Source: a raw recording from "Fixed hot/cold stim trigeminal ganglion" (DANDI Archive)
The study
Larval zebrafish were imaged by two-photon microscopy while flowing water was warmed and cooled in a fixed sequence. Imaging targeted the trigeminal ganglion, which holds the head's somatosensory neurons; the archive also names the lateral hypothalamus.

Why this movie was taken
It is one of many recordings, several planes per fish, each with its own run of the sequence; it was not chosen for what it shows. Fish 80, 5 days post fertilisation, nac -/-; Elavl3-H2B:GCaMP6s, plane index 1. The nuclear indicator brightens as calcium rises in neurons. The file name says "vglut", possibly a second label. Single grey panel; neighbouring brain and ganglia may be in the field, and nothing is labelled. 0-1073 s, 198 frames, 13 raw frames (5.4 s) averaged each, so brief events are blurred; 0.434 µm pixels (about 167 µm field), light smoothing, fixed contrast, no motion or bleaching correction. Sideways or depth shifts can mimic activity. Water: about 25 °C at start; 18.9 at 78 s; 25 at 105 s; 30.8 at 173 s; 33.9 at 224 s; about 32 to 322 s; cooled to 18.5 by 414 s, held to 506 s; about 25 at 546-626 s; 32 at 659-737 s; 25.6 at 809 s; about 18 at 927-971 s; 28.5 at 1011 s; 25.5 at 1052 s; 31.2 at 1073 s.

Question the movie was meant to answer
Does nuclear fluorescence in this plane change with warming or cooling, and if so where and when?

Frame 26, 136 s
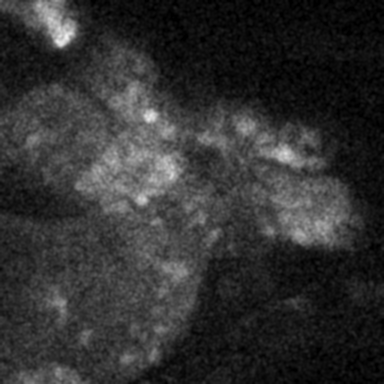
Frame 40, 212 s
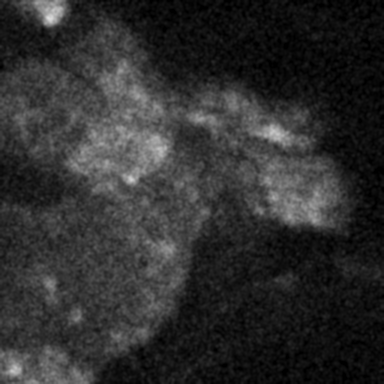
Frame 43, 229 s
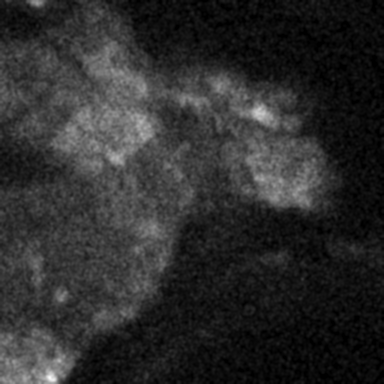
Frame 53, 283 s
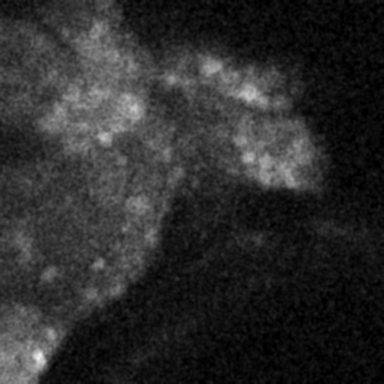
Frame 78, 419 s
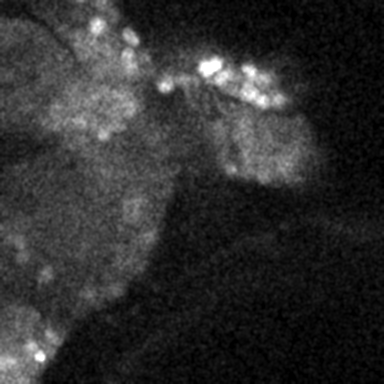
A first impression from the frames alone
A fixed group of lobe neurons fires together in brief bursts without a consistent relation to temperature. Seen: what look like the same nuclei jump about two- to threefold within one or two frames near 120, 365-370, 615-621, 882-893 and 1057 s, with smaller events at 163 and 784 s, and are back near rest in about 5-15 s. The contact-sheet frames at 120, 365 and 888 s show nearly the same pattern of nuclei. Bursts come in steady water near 25 °C, in warming and in cooling. The head hardly moved in four of the seven. Inference: this is a co-active sensory ensemble with a common input (touch, flow, vibration, self-movement) or shared spontaneous drive. Primary sensory neurons are not generally thought to excite each other strongly, so synchrony without visible head movement needs explaining. Tail movement was not seen and could be the hidden trigger. If the lobe is a lateral line ganglion, known efferent suppression during swimming makes a simple self-motion account less straightforward.

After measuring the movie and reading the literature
Head sensory neurons flash together, sometimes during movement
In six recordings from five larval zebrafish, a fixed cluster of 6 to 11 head sensory neurons lit up together for a few seconds, and the head shifted more than usual at most of these moments, but whether movement causes the flashes was not tested.

What could not be tested comes first. There is no tail record, no flow log and no paralysed fish, and each frame averages 5.4 s, so neither the cause of these bursts nor the order of movement and firing is known.

The first reader saw one group of head sensory neurons flash together at odd times and asked what could synchronise cells that are not thought to excite each other. The flashes are real. In the main movie about ten nuclei rise by 40-180% (median) in the same frame and are near rest one or two frames later. Ten of eleven were seen together; shuffled cells never gave more than seven. In the two bursts with a still head, brain texture is normal. In three others it is degraded, so blur or a small depth change affects those amplitudes but cannot explain the group.

All five other recordings, one from the same fish and four from other fish, have such a set: 6-11 nuclei over the six recordings, against at most three after shuffling. Membership found in the first half holds in the second half in five recordings and poorly in fish 45. Averaging could make cells that fire seconds apart look synchronous, but it could not choose the same cells each time.

Bursts tend to come with movement. Brain displacement at onset is above the usual median in 54 of 60 usable onsets, but in the top tenth in only 25. Five recordings pass an exact circular-shift test (p 0.016 or less); fish 45 does not (p 0.098), and only 3 of its 8 onsets exceed their local median. Over the six recordings 93 of 158 large-motion frames have no burst nearby, and burst size does not follow displacement in fish 60 and 45. So movement is associated, neither sufficient nor shown to be needed. The first reader's four still bursts are really two.

Temperature matters in some fish. All 12 onsets in fish 45 and 5 of 6 in fish 53 are above 28 C; the other four recordings show no significant excess. That warmth acts by making larvae move is inference, and fish 45, the warmest case, is also the one without a motion link.

I favour mechanosensory input from self-movement, at about 60%. A pump disturbance (weak coincidence across runs), a motor-copy signal and a spontaneous ensemble remain possible. Which ganglion holds the cluster is unknown.

Brehm and colleagues (PMC10423815) report strong spontaneous trigeminal transients of unclear source. What remains as new, in the passages read, is joint firing of a fixed cluster and its association with head displacement. This is a modest, repeatable finding.

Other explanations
1. Image artefact (<3% for the bursts as a whole): against, the still bursts have normal brain texture and at onset non-member nuclei of the same ganglion rise 0.00-0.05 while members rise 0.35-1.19. For: moving bursts have degraded texture, so their amplitudes are less certain.
2. Pump, valve or bubble disturbance that both moves and excites (15%): frames 30-32 have onsets in several runs; same-frame coincidence 36 vs 24 expected, p 0.05-0.07; within one frame p 0.09-0.12. Between the two runs of fish 80, 2 of 8 onsets fall within 2 frames. No flow log; not excluded.
3. Motor copy, efferent or dopaminergic input without mechanics (12%): fits still bursts; not testable here. Known cholinergic efferents inhibit some lateral line hair cells (PMC6947483).
4. Spontaneous co-active ensemble (8%): fits still bursts and fish 45; motion excess in five recordings speaks against it as the whole story.
5. Direct heat sensing (2%): discrete bursts on warm plateaus, and bursts at 19-25 C as well.

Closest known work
Nearest opened: PMC10423815 (Brehm 2023). Same: strong spontaneous GCaMP6s transients in larval trigeminal neurons in many recordings, source unclear, pattern generator or efferent input suggested. Left as new: joint firing of a fixed cluster, and its association with head displacement; the passages read do not report these (not the whole paper was read).
PMC6947483 (opened): motor-copy efferents inhibit a subset of posterior lateral line hair cells in fictive swimming; same topic, opposite sign, different ganglion.
PMC8530527 (opened): corollary discharge reshapes lateral line reafference; single posterior afferents.
PMC5985529 (Haesemeyer 2018) could not be opened; an Odstrcil 2022 paper cited by Brehm was not read. Either could hold related results.

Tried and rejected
Chance overlap of independent cells: rejected. Depth shift as the whole cause: rejected by the still bursts, though moving bursts do blur. 'Bursts only near 25 C': not upheld (weaker ones at 28-30.5 C; other fish mostly warm). Valve locking across runs: undecided. Whole-field motion could be pulled by bright nuclei, so it was repeated on brain only; a check stopped on my typing error in a temperature list. Two of my first statements were wrong and are withdrawn: p<0.001 (the circular test cannot go below about 0.005), and frame 24 as motion without a burst (it is the return after frame 23). Whole-field burst average: the five bursts share mainly the outer lobe; the two still ones also show chain cells, which rise with cooling then. Indicator decay not pursued at 5.4 s.

